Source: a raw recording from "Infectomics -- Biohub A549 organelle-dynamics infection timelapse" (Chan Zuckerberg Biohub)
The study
The archive films live A549 human lung adenocarcinoma cells carrying a fluorescent organelle reporter, in 3D over time on a label-free and light-sheet microscope, uninfected or infected with Zika or dengue virus. With this marker there are 12 uninfected, 6 Zika and 12 dengue fields.

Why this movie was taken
It is one of many routine fields, not chosen for what it shows, and may be uneventful. Dengue virus was added at MOI 5. Top panel: fluorescence, green = G3BP1 (cytosolic; gathers in stress granules), magenta = mCherry infection sensor. From general knowledge, not the record, such sensors are anchored in the endoplasmic reticulum and move into the nucleus once cut by the viral protease. Bottom panel: label-free phase of the same field, one plane. 22 frames, 27.8 min apart, from 5 to 14.73 h after infection (archive's time taken as the first frame); 0.190 µm per pixel. Fluorescence is a projection that may not span whole cells, at fixed contrast with gamma 0.7; the brightest parts can saturate. Bleaching, drift and focus are uncorrected. Fields of one well may overlap. There is no pre-infection footage.

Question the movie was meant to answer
Do the distributions of G3BP1 and the sensor, and the cells' appearance in phase, change over these hours, and if so when and in which cells?

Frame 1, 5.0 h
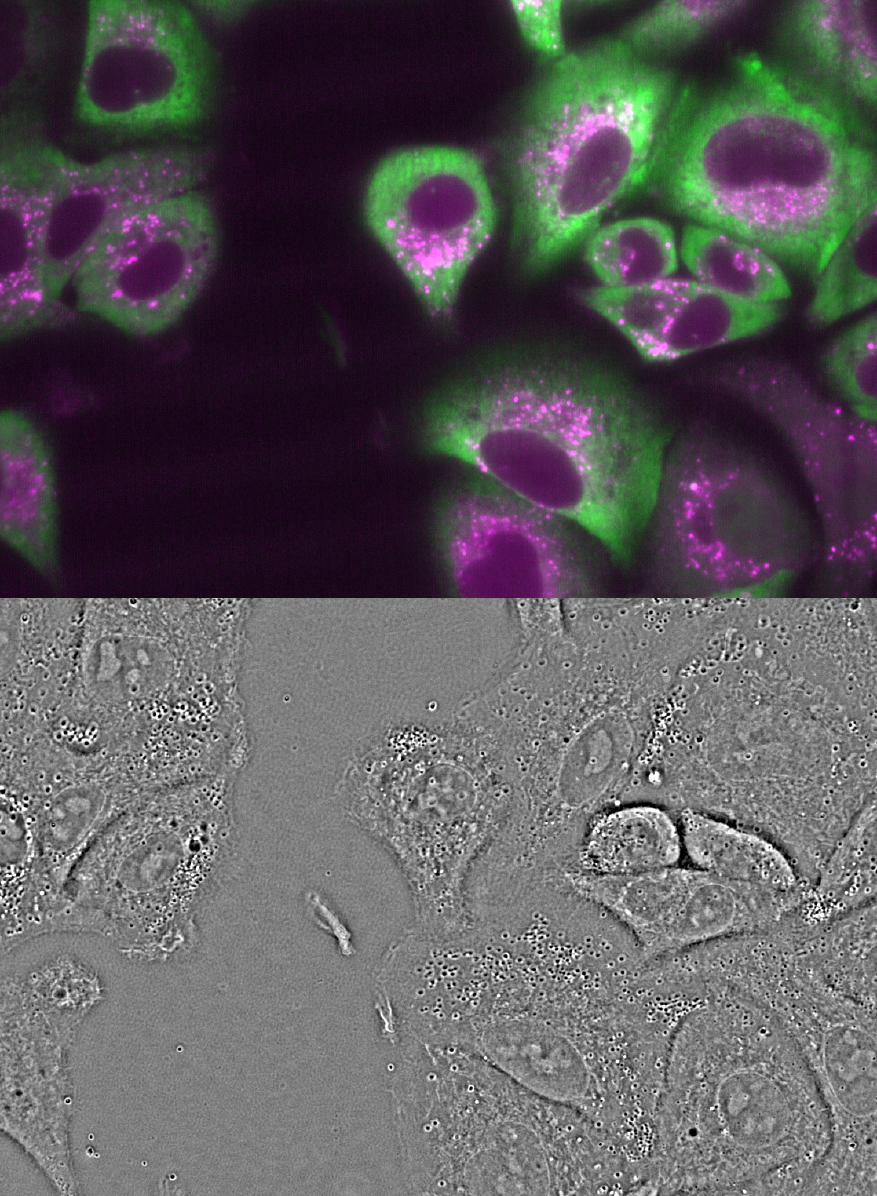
These A549 lung epithelial cells are at an early stage of possible dengue infection, and neither reporter yet shows a clear response. Dengue enters by endocytosis, and its RNA is translated and copied at the ER, where the NS2B-NS3 protease cuts the viral polyprotein. An ER-anchored sensor cut by that protease would release mCherry to the nucleus. G3BP1 is an RNA-binding protein that condenses with stalled mRNAs into stress granules when translation initiation is blocked; in other work, dengue often restrains this response. The movie therefore asks whether protease activity appears, and whether the cells mount or avoid a stress response.

G3BP1 is now smooth through the cytoplasm and excluded from nuclei, with no evident granules, so translation is probably not broadly arrested. Its level varies between cells, being very low in a few. The sensor is mostly in perinuclear puncta rather than a clean ER network; these may be lysosomes, where mCherry resists degradation, or aggregates. The faint, even nuclear signal could be uncut background, so it is a baseline rather than proof of cleavage. In phase, the cells are mostly spread, with intact nuclei, clear nucleoli and many refractile droplets or vesicles. Two small, thicker neighbours may be recent daughters.

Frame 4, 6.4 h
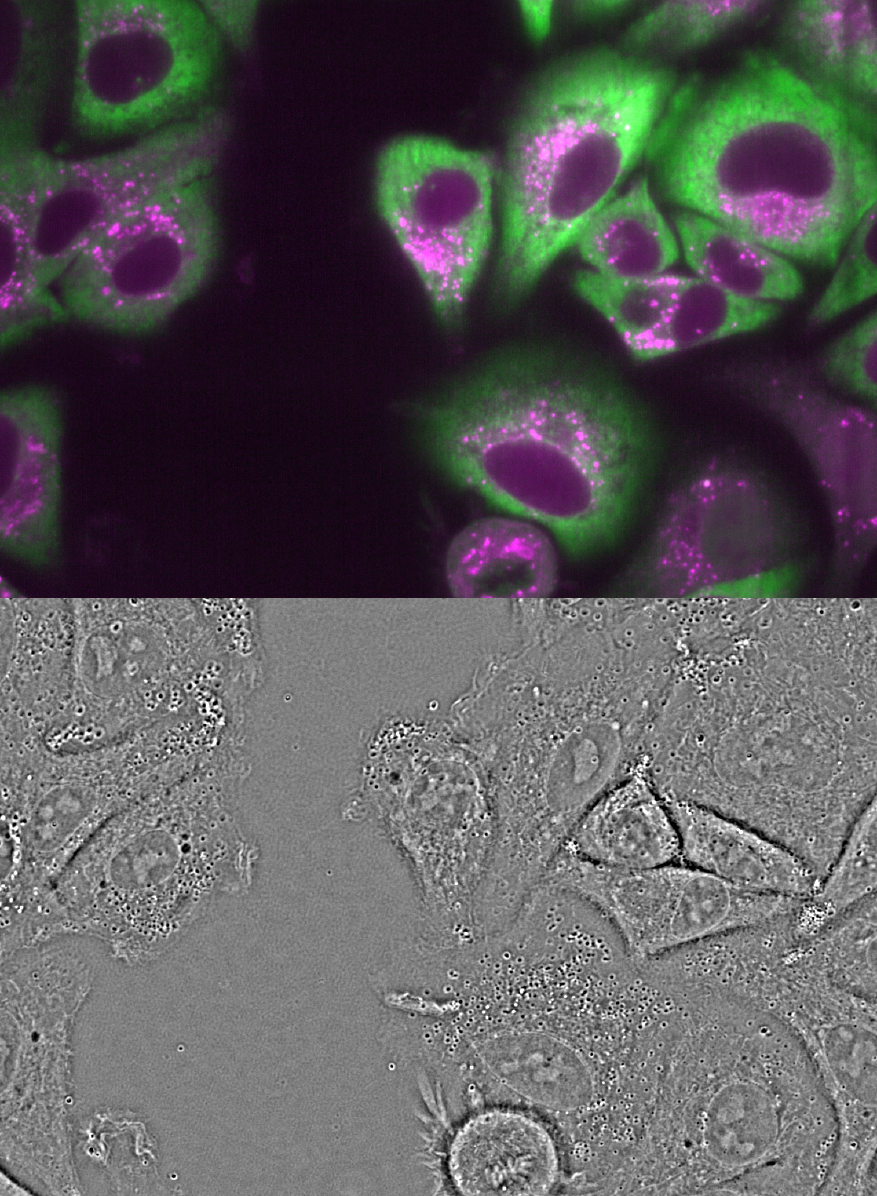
One cell at the edge of the open gap has entered mitosis, so it was still able to cycle whether or not it is infected. It was flat with an intact nucleus at 5.9 h. By 6.4 h it has rounded up, leaving retraction fibres on the substrate, and phase shows condensed chromosomes without a nuclear outline, probably in prometaphase or metaphase. Mitotic cells typically loosen their adhesions and raise cortical tension to make room for the spindle. Its nuclear mCherry has given way to a diffuse signal, with puncta around a darker centre where the chromosomes probably lie. Breakdown of the nuclear envelope explains this mixing, so it says nothing about protease cleavage.

The two small neighbours flatten and become angular, with nucleoli clearer in phase; this fits daughters respreading after division, though that division was not filmed. Elsewhere G3BP1 stays smooth, and no interphase nucleus shows a sustained gain of mCherry, so neither stress granules nor protease activity is evident yet.

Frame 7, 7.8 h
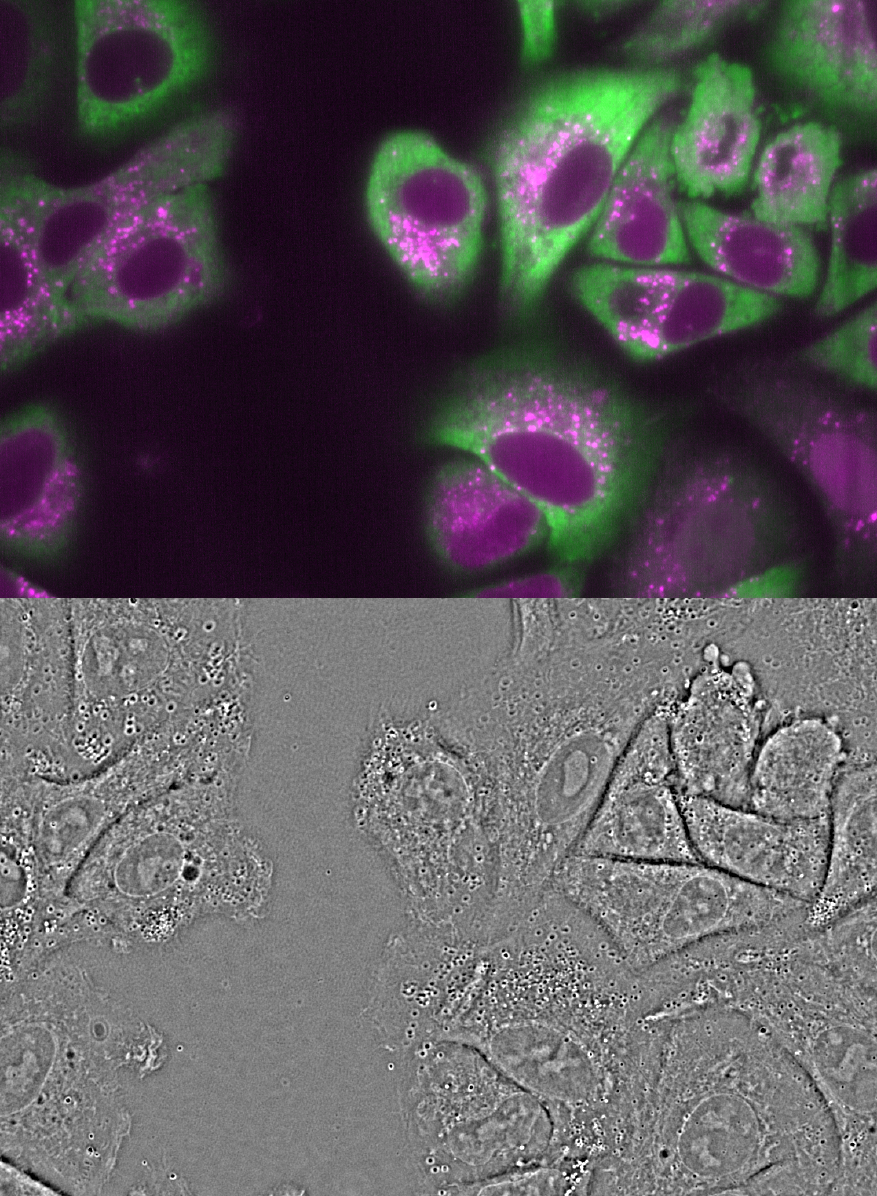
Two cells complete divisions in this interval, and the later one goes from flat to two daughters in under an hour, so mitosis is not stalled here. The earlier mitotic cell has divided by 6.9 h: a daughter has respread with a whole nucleus, and its sister probably lies at the field edge. Diffuse mCherry already fills that daughter's nucleus, probably a soluble pool re-imported once the envelope closed, so this gain is not evidence of new cleavage.

The large cell with the indented nucleus is flat at 6.9 h, rounded at 7.3 h and two daughters by 7.8 h. Their compact chromatin still excludes both reporters, with puncta shared around it, fitting telophase before nuclear import resumes. Their blebbing edges probably reflect cortical contraction that relaxes as they respread. G3BP1 passes smoothly to both, without granules.

One low-G3BP1 interphase cell shows the first clear sensor gain: its nuclear mCherry has climbed step by step to about twice its 5.0 h level. The triangular cell and the G3BP1-rich cell above the first-division daughter rise more weakly, by about 1.4 to 1.5 times, while the adjoining, prominent-nucleolus and gap-edge cells stay flat. A focus shift across the field would not pick out single nuclei, so early cleavage is plausible, though local thickness could still contribute.

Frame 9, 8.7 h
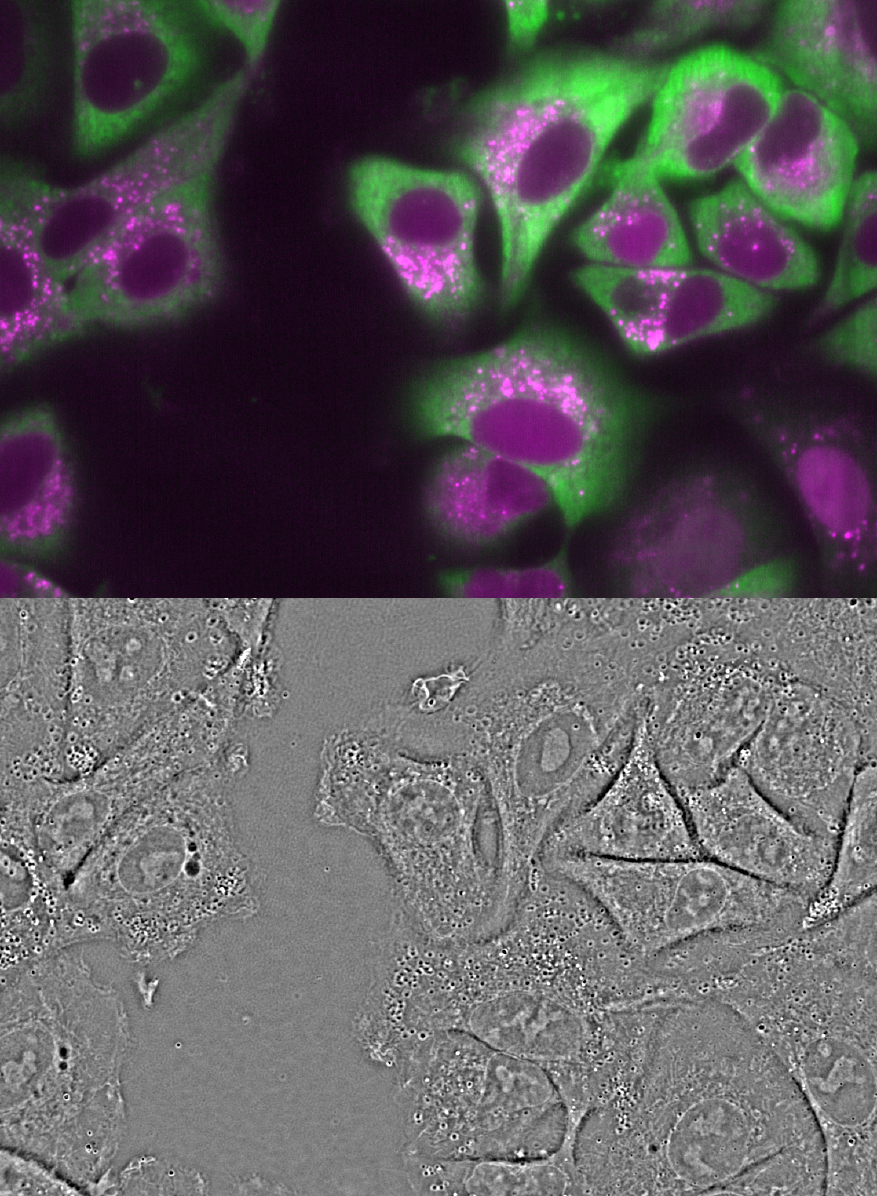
The newly divided daughters leave mitosis quickly and rebuild interphase cells. Their blebbing stops by 8.2 h, and closed nuclei now exclude G3BP1 while mCherry puncta regroup on one side, probably around the centrosome as microtubules re-form. Nuclear mCherry returns with envelope closure, so it fits re-import of a soluble pool better than new cleavage. By 8.7 h the pair is flatter and packed among its neighbours, with bright, smooth G3BP1; that brightness may partly reflect cell thickness.

Nuclear sensor is now rising in several interphase cells that have not divided on film. The low-G3BP1 cell near the field edge reaches about 2.5 times its 5.0 h level, and its low-G3BP1 neighbour begins to follow. The triangular cell and the large, G3BP1-rich cell above the first-division daughter have both about doubled, so the gain is not tied to low G3BP1. The adjoining, prominent-nucleolus and gap-edge nuclei have barely changed. This selectivity fits viral protease becoming active in some cells earlier than in others; an ER-anchored dengue reporter began moving to nuclei at about 8 h in other work (PMC9640912). It is not direct proof of infection in these cells.

The isolated cell beside the gap extends a thin lamella into it and pulls partly away from its neighbour, so it remains motile. No cell shows stress granules or evident damage.

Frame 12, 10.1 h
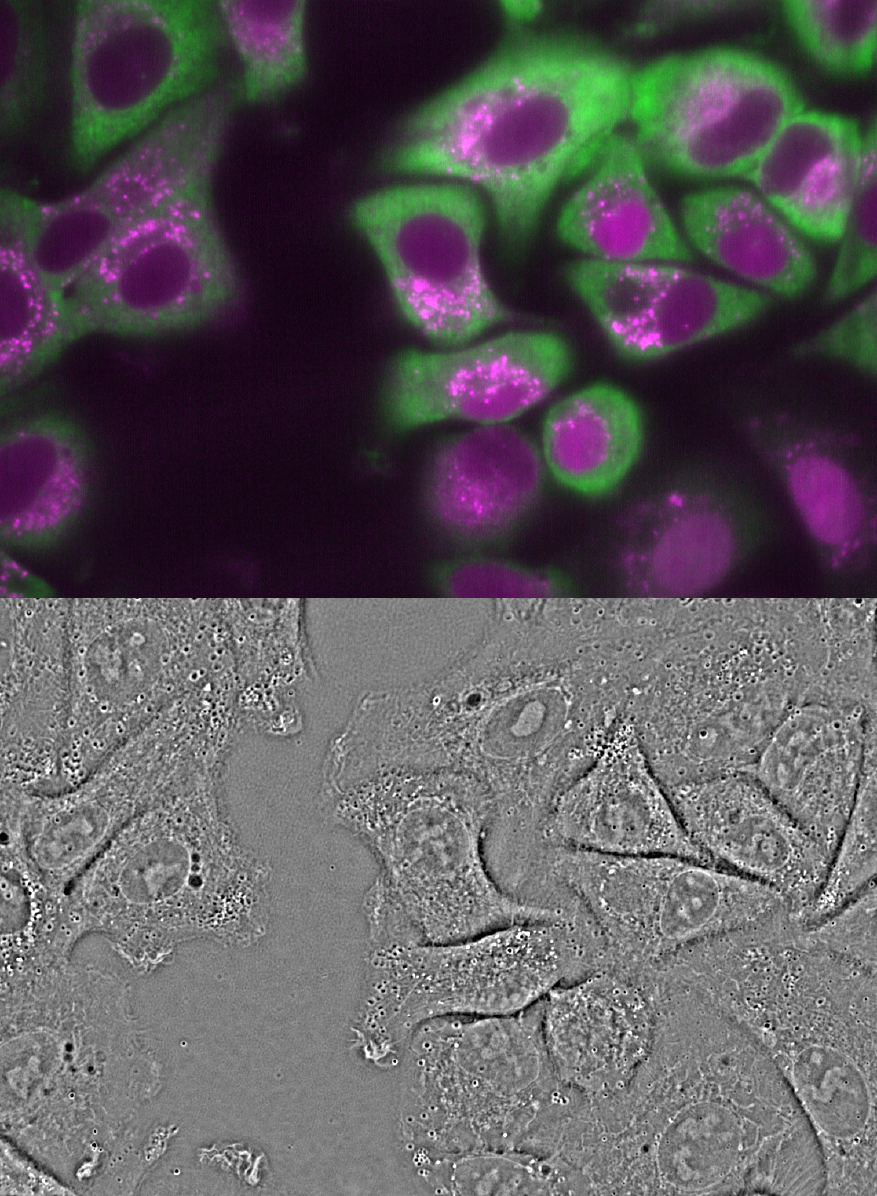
Division continues: two more cells divide here, so cells in this field can still pass the mitotic checkpoint. The large cell above the first-division daughter is flat with a whole nucleus at 9.2 h. By 9.6 h it has rounded, with G3BP1 spread through it except at a dark chromosome mass, probably near metaphase, and a retraction fibre still anchors it. By 10.1 h two daughters have closed nuclei that exclude G3BP1; one is elongated and holds most of the mCherry puncta, its sister is still round, with fewer. Puncta probably partition by chance. A cell at the top field edge also rounds at 9.2 h, blebs at 9.6 h and is flat with a closed nucleus at 10.1 h, probably one daughter of a division cut by the frame.

The large cell had already doubled its nuclear mCherry before it rounded up. Its daughters are therefore probably re-importing sensor released before mitosis, at a slightly higher concentration in smaller nuclei, and not merely a background pool.

The triangular cell keeps gaining without mitosis, to nearly three times its 5.0 h level, and its small neighbour rises more weakly. The adjoining cell's nucleus rises little, which argues against a field-wide focus shift and for early protease cleavage in particular cells. G3BP1 remains smooth, so stress granules are still absent.

The bright cell with the prominent nucleolus spreads a lamella into the gap while its tail shortens, consistent with active migration.

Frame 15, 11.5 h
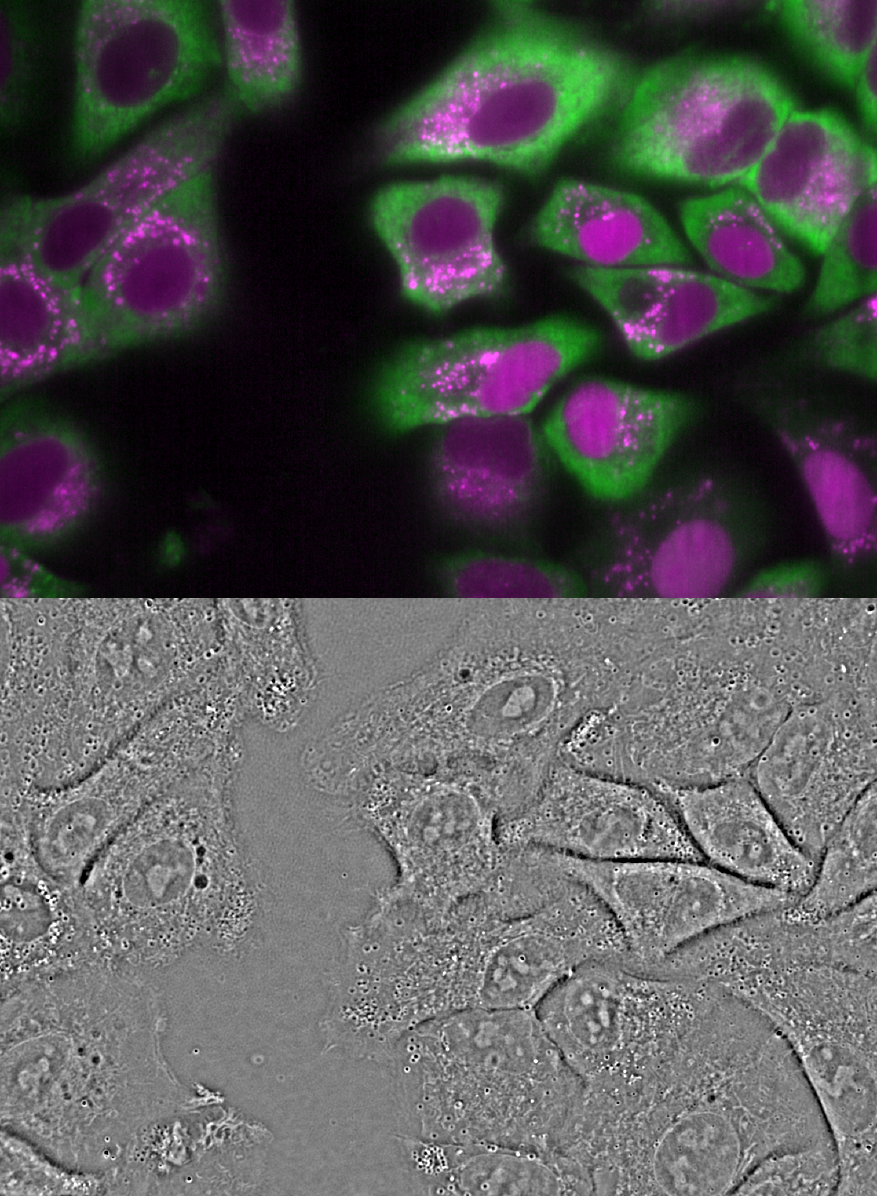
The two sisters from the third division finish rebuilding interphase cells. The rounder one spreads into a polygon by 10.6 h and flattens further. Nucleoli sharpen in both nuclei, fitting resumed ribosomal RNA synthesis, and puncta gather beside each nucleus. Their nuclear mCherry keeps rising in both, by about a third since 10.1 h, more than an hour after the envelopes closed. Re-import alone should level off: the second-division daughters have stayed nearly flat since their nuclei re-formed, and the first-division daughter touching the sisters has dimmed. A continuing supply of cleaved sensor in the sisters is the better explanation.

The triangular cell's nucleus brightens further while the cell retracts its upper tip and becomes lozenge-shaped, and its small neighbour's nucleus brightens modestly. The adjoining cell remains much dimmer. This cell-to-cell difference would suit unequal viral protease activity, but infection is not shown directly. The two low-G3BP1 cells also keep gaining nuclear sensor despite being thinly spread in phase, which makes thickness a weaker explanation.

G3BP1 remains smooth, so no stress-granule response is evident. The prominent-nucleolus cell withdraws its tail while its lamella holds the gap edge.

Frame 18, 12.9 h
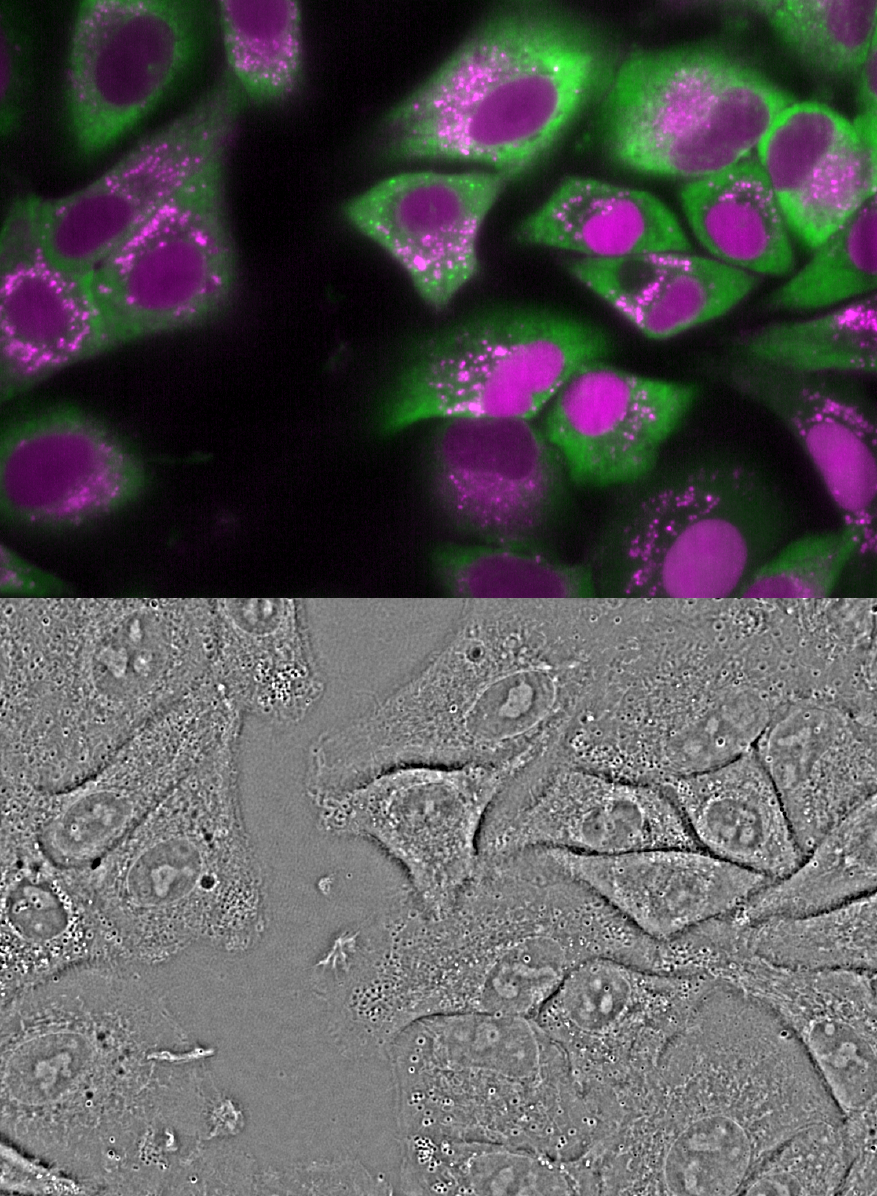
G3BP1 begins to condense, probably this field's first stress-granule response. At 12.4 h small G3BP1 puncta appear in the cell at the top field edge, the probable daughter of the division there, and they are still present at 12.9 h. The gap-edge cell below the prominent-nucleolus cell is smooth through 12.4 h, then at 12.9 h carries puncta through its whole cytoplasm. These do not sit on the mCherry puncta, and neighbours in the same slab stay smooth, so neither signal bleed-through nor a field-wide focus shift explains them. Viral double-stranded RNA activating PKR, which blocks translation initiation, could cause this; so could other stress. Small puncta could also be RNase L-dependent bodies, which contain G3BP1 but differ from stress granules (PMC7008361). Both cells still have low nuclear sensor. Over the same hours the gap-edge cell pulls in its sides and becomes a compact, concave triangle, fitting contraction and loss of adhesion.

Nuclear mCherry keeps climbing in the third-division sisters, now nearly three hours after mitosis, and in the triangular cell and its small neighbour. The rise has also spread: the adjoining cell gains by more than half since 11.5 h, and most previously dim nuclei rise. That favours continued supply of cleaved sensor, starting later in some cells. The sisters' G3BP1 remains smooth.

